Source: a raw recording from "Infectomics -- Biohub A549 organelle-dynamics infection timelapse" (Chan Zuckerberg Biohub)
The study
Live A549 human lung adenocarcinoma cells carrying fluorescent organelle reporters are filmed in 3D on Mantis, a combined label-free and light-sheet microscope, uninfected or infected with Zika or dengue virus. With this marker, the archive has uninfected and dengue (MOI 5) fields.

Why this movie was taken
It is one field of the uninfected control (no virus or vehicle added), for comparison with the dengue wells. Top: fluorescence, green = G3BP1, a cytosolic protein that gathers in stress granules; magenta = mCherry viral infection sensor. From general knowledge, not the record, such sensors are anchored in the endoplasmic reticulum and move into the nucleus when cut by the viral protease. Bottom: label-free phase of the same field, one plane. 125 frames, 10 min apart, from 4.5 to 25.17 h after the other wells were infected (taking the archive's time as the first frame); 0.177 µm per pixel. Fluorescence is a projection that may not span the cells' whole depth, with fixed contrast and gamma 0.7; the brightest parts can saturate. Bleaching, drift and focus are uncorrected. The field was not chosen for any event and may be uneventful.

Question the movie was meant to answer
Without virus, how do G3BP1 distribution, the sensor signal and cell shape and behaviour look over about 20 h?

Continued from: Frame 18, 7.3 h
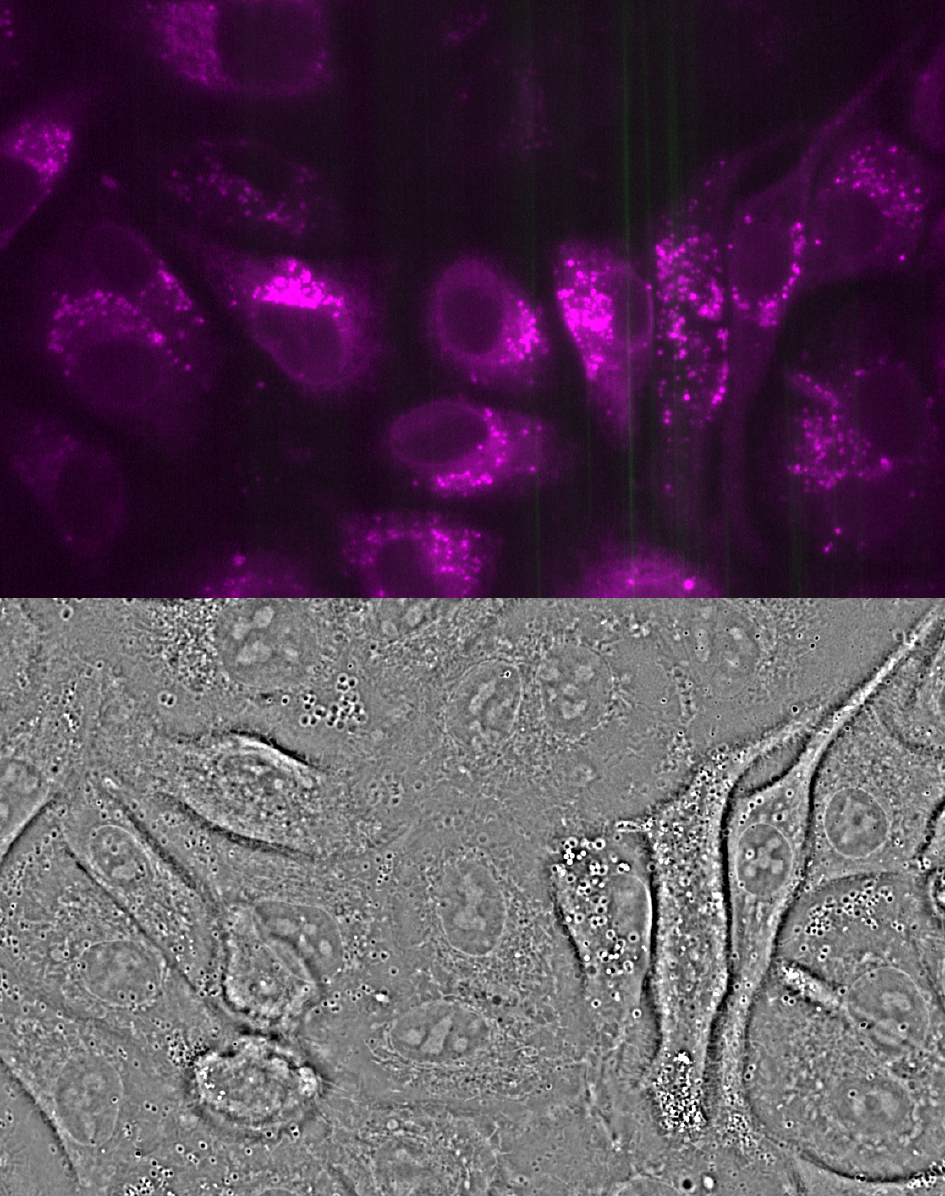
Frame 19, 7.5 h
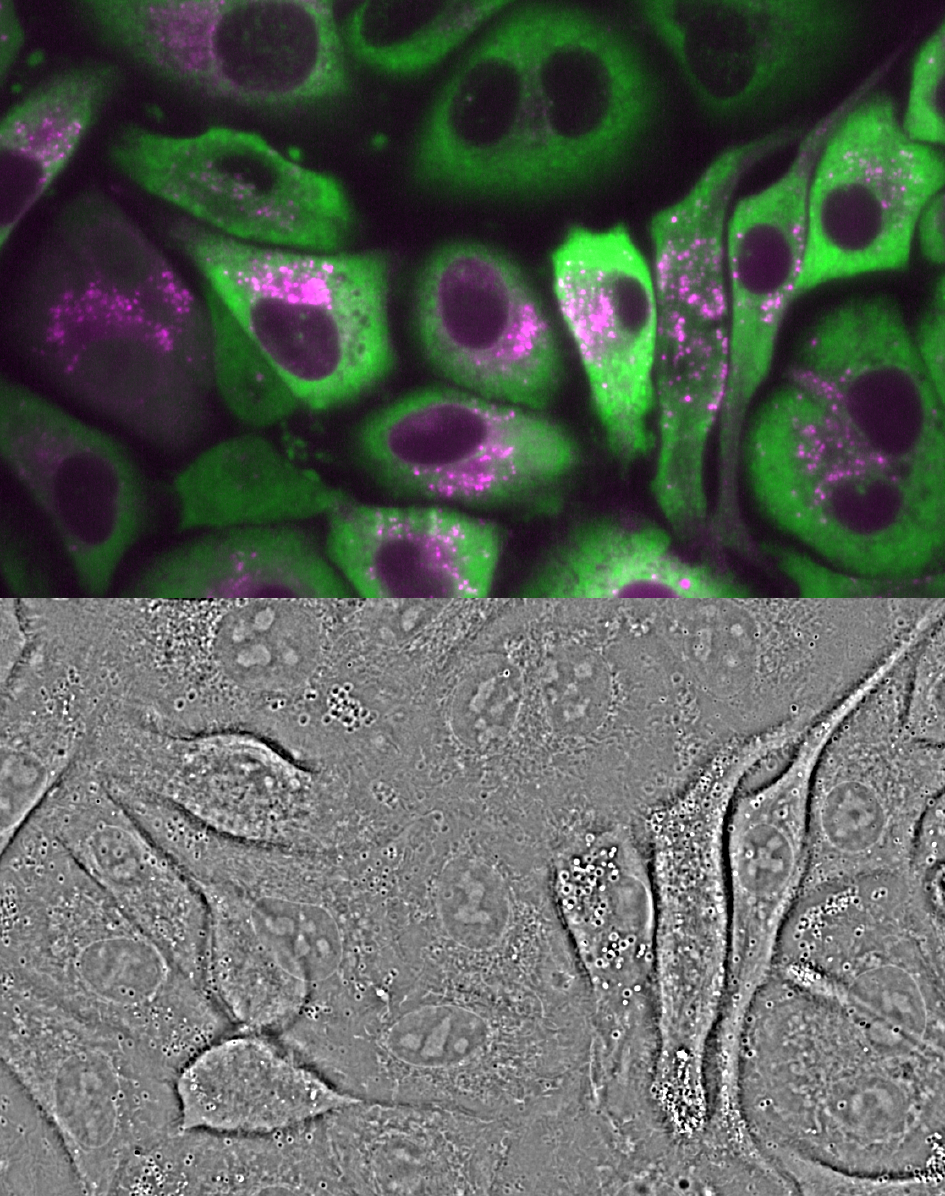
The rounded cell has most likely completed division, and its two products are already re-adhering. Within ten minutes the rough, compact bodies flatten into two smooth-edged cells of similar size, meeting at a narrow junction. The lower one draws out a tapered process along the substrate, and the upper one wedges against its neighbours. Such quick spreading fits daughters rebuilding adhesions as mitotic cortical tension relaxes, and makes death by fragmentation unlikely. Both contain smooth G3BP1 with no granules. Neither yet shows a distinct G3BP1-poor nucleus, perhaps because the new nuclei are small, still re-forming or outside the sharp part of the projection. A few G3BP1-positive flecks lie near the daughters, possibly membrane left behind during retraction.

G3BP1 returns in all cells with its usual cell-to-cell differences, confirming the dropout. The vesicle-laden cell now holds a broad, G3BP1-rich upper edge, concave between two corners, as expected of an edge under tension between adhesions. Nuclear mCherry shows no clear rise.

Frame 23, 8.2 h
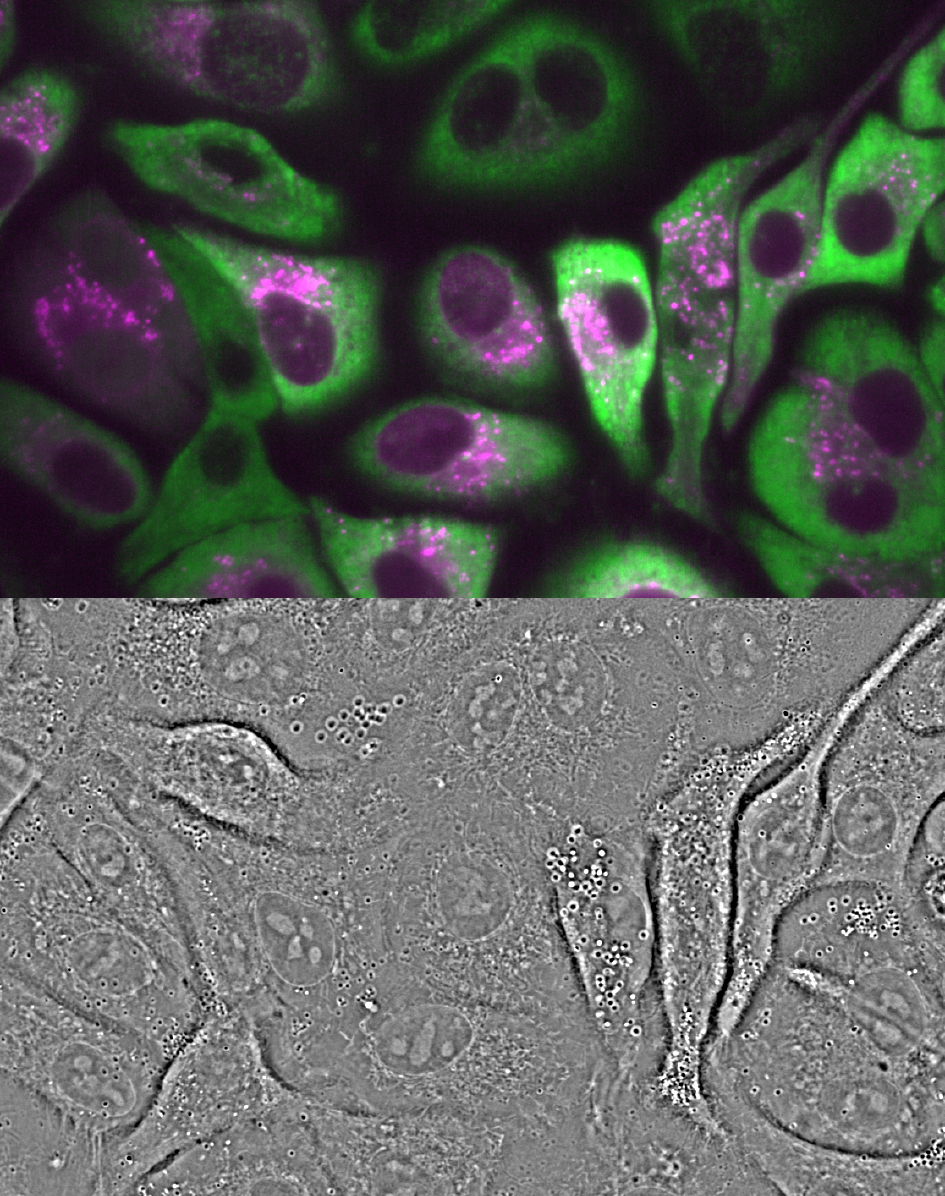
The division is now well supported: both daughters have rebuilt nuclei that exclude G3BP1. Small G3BP1-poor nuclei appear by 7.8 h and are distinct in both cells by 8.2 h, as expected once new nuclear envelopes close and restore the barrier to this cytosolic protein. The nuclei sit on either side of the narrow junction, where a midbody may remain, though none is resolved. The upper daughter elongates between its neighbours and the lower one spreads into a broad triangle.

The spindle cell's partner loses its tail again. Its tip detaches by 7.8 h, blunts beside the vesicle-rich foot, then draws upward through 8.2 h, so this retraction is more gradual than the first. The spindle cell's foot holds while its lower body slims and many sensor puncta gather higher up.

In the vesicle-laden cell, sensor puncta appear in the upper corner as large vesicles move there, so the two may travel together. In the upper cell of the central pair, the sensor cluster has moved further round, toward the partner. Elsewhere G3BP1 stays smooth, and nuclear mCherry shows no clear rise.

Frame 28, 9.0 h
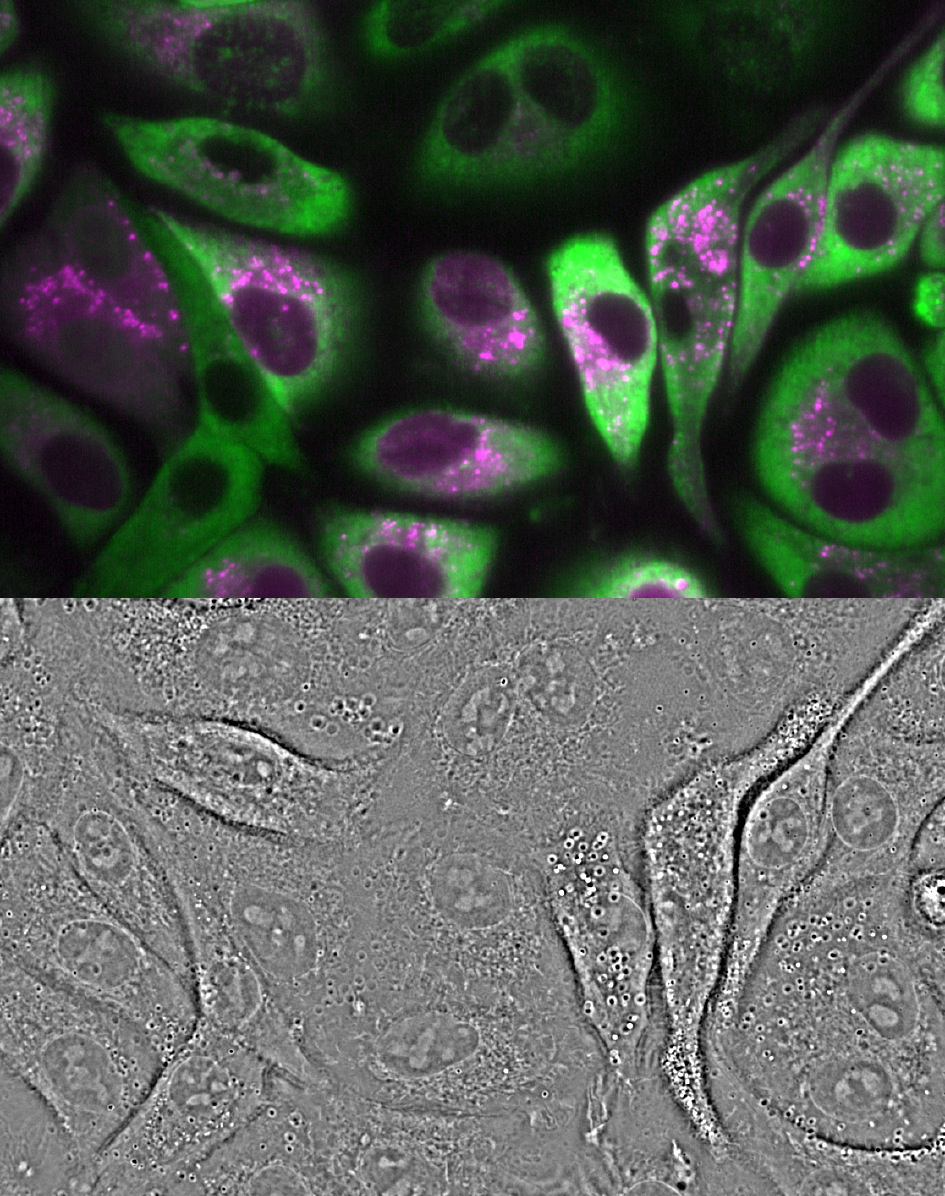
The two daughters are moving on from division into G1-like spreading. Their nuclei enlarge, and phase now shows outlines with internal nucleoli, as expected when nuclear import and ribosomal RNA synthesis resume after mitosis. The lower daughter withdraws its side corner around 8.5 h and elongates away from its sister. From 8.7 h the upper one extends a process past the junction, so the sisters are migrating past each other.

The large binucleate cell smooths into an even oval: the phase-bright cleft across it is gone by 8.7 h. Its cluster of round droplets stays together until 8.8 h, then scatters by 9.0 h, probably as their tethering or transport changes, although a focus shift may exaggerate this.

The spindle cell's vesicle-rich foot loses its blunt cap and extends into a tapered tail. With its sensor puncta gathered above, an oval area lacking G3BP1 becomes distinct by 9.0 h, probably its nucleus. The vesicle-laden cell shortens at its lower end, then tapers again.

A compact, granular G3BP1-positive body at the field edge, present since the first frame, is probably a dead cell or fragment. Elsewhere G3BP1 stays diffuse. The mCherry baseline drops in empty areas too at 8.3 h, an acquisition change, and nuclear mCherry shows no rise.

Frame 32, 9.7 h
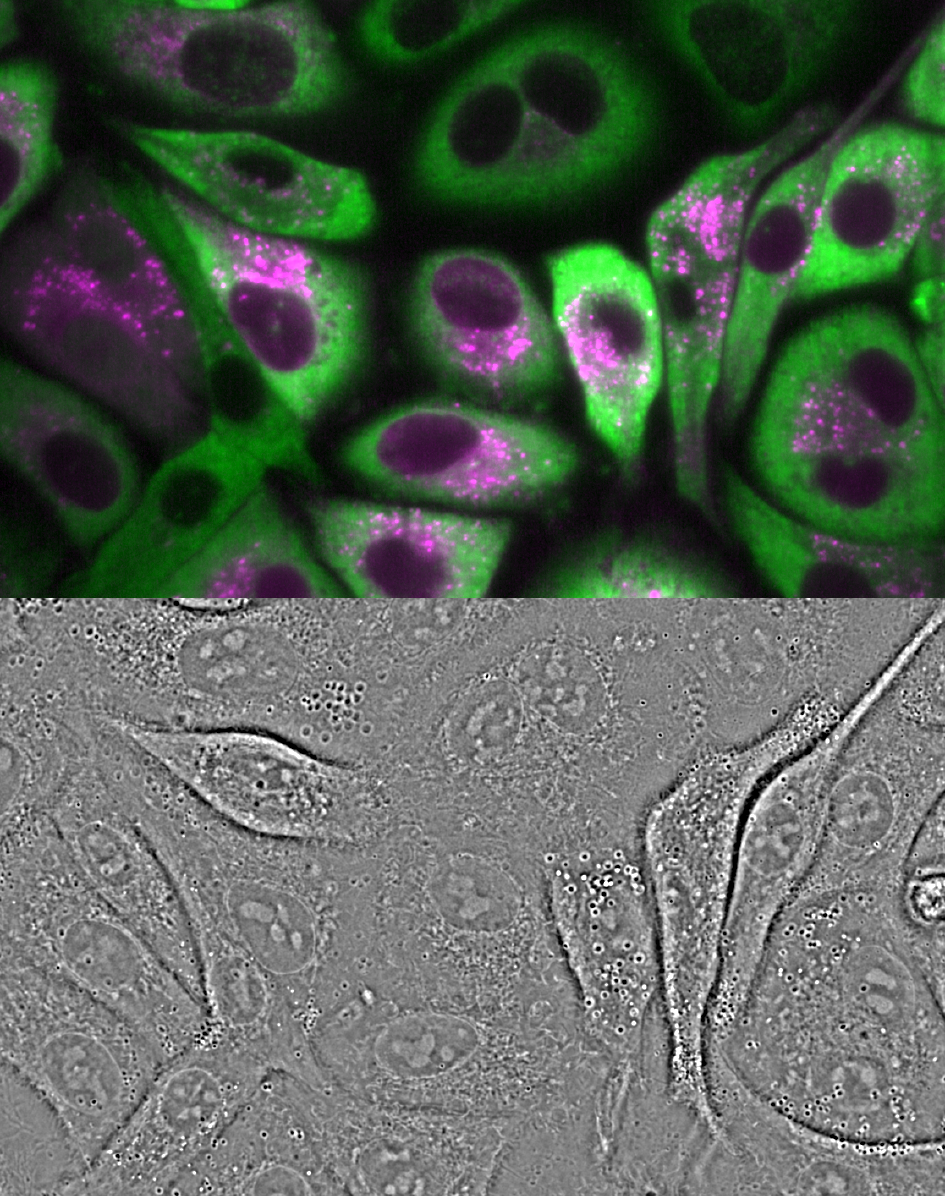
The upper-left elongated cell is migrating as a polarised cell: its broad, G3BP1-rich end advances about 5 µm toward the central cells while its opposite end draws in to a smooth taper. This suggests actin-driven protrusion coupled to rear contraction, though neither is labelled.

The vesicle-laden cell broadens at its upper edge. By 9.7 h its large vesicles have spread from the upper cluster through the body, crowding its nucleus, and its sensor puncta spread with them while G3BP1 around them forms no granules. The spindle cell's tapered foot briefly blunts at 9.3 h, then slims into trailing threads.

Both daughters keep clear nuclei and look flatter. Several central and upper cells gain visible G3BP1 cytoplasm together, which more likely reflects a different depth than synchronous spreading or new expression. In the sensor-rich cell left of the central pair, small round G3BP1-poor spots lie beside the nucleus, as they have since the first hours; they are probably vesicles or droplets excluding the protein. G3BP1 otherwise stays diffuse, and nuclear mCherry shows no clear rise.

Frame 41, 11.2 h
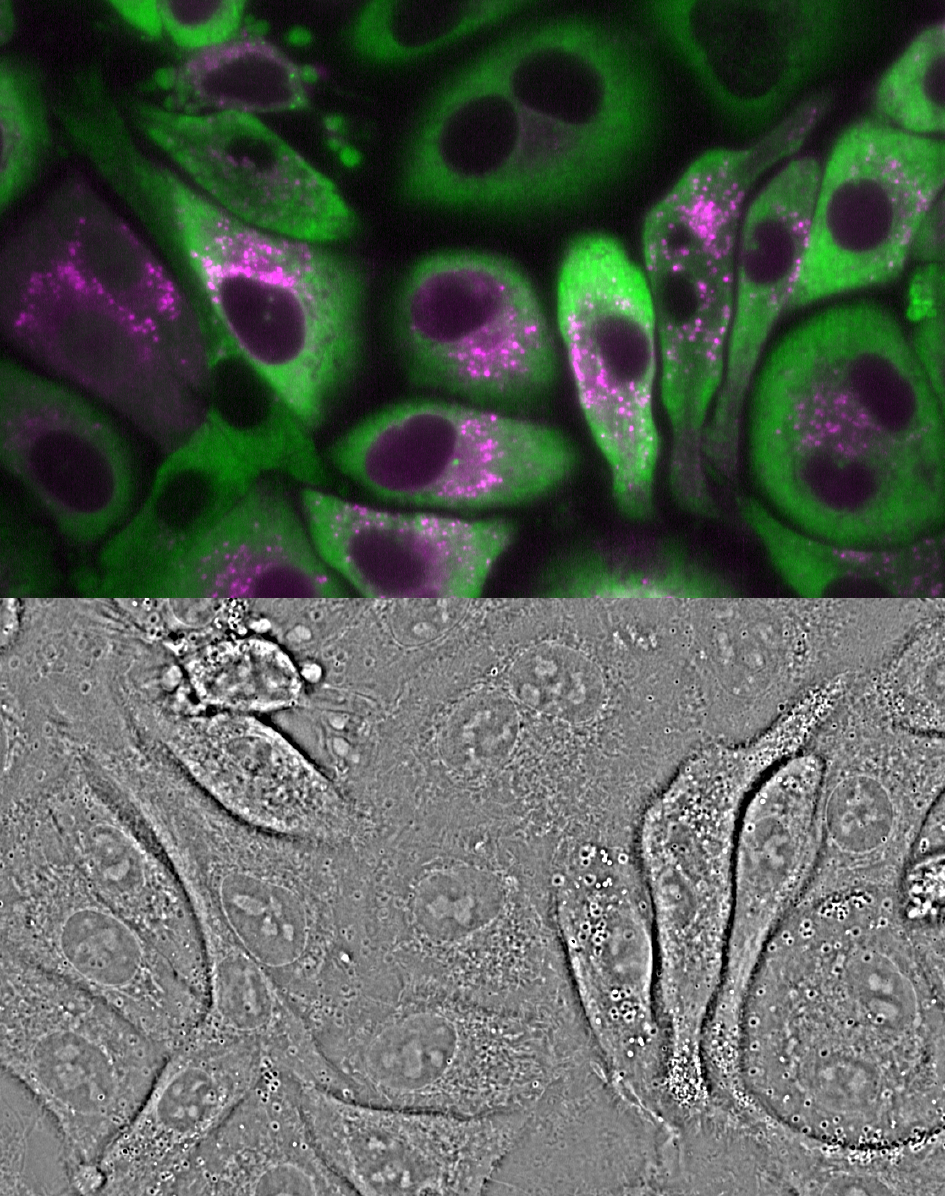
The large cell at the upper left collapses with violent blebbing. At 10.8 h it is still spread around a clear nucleus; at 11.0 h G3BP1-filled blebs line its edge; by 11.2 h it is a shrunken, rough body ringed by blebs, with thin strands marking its former footprint. G3BP1 largely leaves the central body but fills rounded blebs and detached fragments, which points to cytoplasm being pushed out by cortical contraction, not stress granules. The G3BP1-positive specks beside it at 10.5 h may be early shedding. The onset of apoptosis is one reading, but reversible blebbing after sudden loss of adhesion looks the same at this stage, and blebbing mitotic entry is not excluded. With no virus present, its residual mCherry cannot indicate infection.

The spindle cell's partner loses its long upper process between 10.7 and 10.8 h and ends bluntly, another abrupt adhesion failure. The vesicle-laden cell instead elongates downward, its sensor puncta stretching along it while a G3BP1-rich cap stays at the upper end. The compact body at the field edge breaks into lumps, as expected of a dead remnant. Surviving cells show diffuse G3BP1 and no rise in nuclear mCherry.

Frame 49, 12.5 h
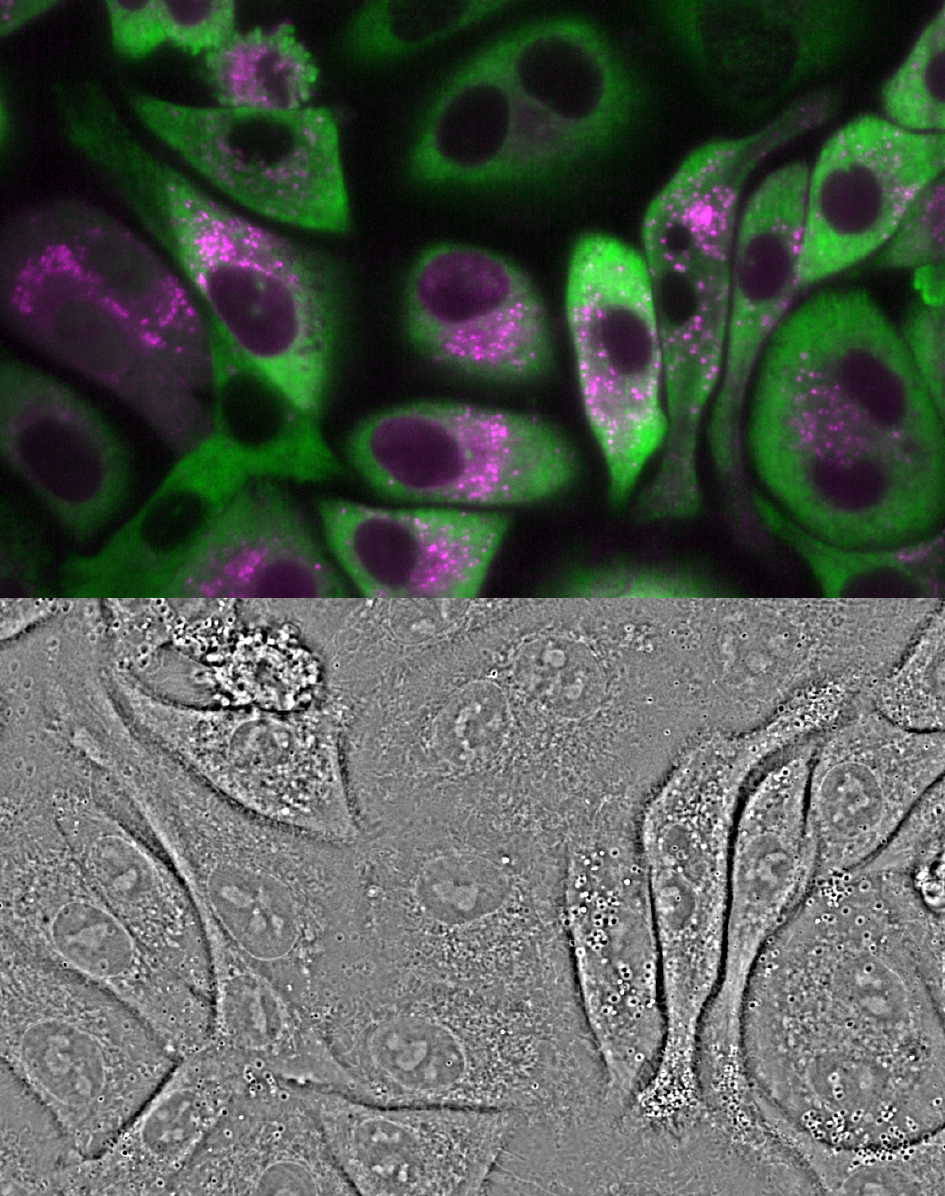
The large upper-left cell stays a compact, blebbing ball: it forms no daughters, which argues against mitosis, but it also does not break apart, so apoptosis is not established. Its mCherry sits in the shrunken core, while G3BP1 remains in the bead-like blebs around it, so its cytoplasm is still enclosed by membrane. The G3BP1-filled fragments that lay beside it are gone by about 12.0 h, through drift, breakdown or uptake by a neighbour.

The cell just below spreads as its neighbour collapses. Its pointed end broadens by 11.5 h, then becomes a straight edge between two sharp corners by 12.3 h, probably lamellipodial advance followed by tension between new adhesions.

The vesicle-laden cell draws in its lower tip to a G3BP1-rich point, while the spindle cell's foot regains a blunt, vesicle-packed end, so both remain in their shape cycles. Two ovals in the spindle cell now exclude G3BP1. The larger shows nucleoli in phase; the smaller may be a second small nucleus or a vacuole.

Living cells keep diffuse G3BP1. One small central nucleus looks slightly richer in mCherry at 12.5 h, but this is within the uninfected haze so far.

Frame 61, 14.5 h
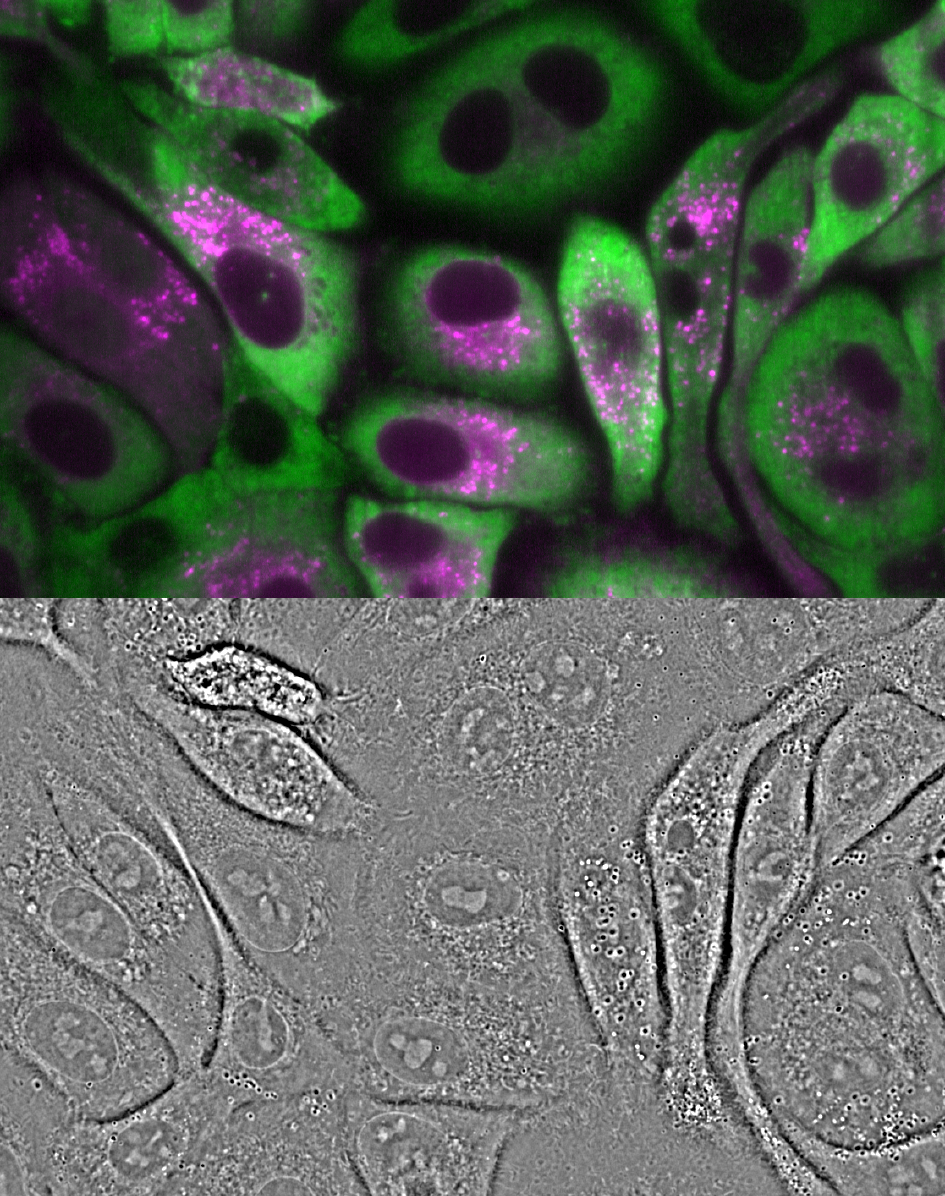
The collapsed upper-left cell recovers its shape, so its collapse was prolonged reversible blebbing rather than completed apoptosis. It is still a rough ball at 12.8 h, pushes out short projections by 13.2 h and becomes an elongated, sharply bordered cell by 13.5 h. It holds that form through 14.5 h, with fine processes at one end. Its blebs are largely gone and G3BP1 is again seen along its body, so the membrane probably reattached to the cortex and adhesions re-formed. Its dense, granular interior hides any clear nucleus, so damage or later death remains possible.

As it spreads, the cell below loses its straight edge and tapers, perhaps through changing contact or tension. The spindle cell's partner regrows a long lower process. The vesicle-laden cell's pointed tip blunts, and fewer of its large, high-contrast vesicles remain.

The small central nucleus shows no continued mCherry rise, supporting background haze. G3BP1 stays diffuse in the spread cells, without new stress granules.

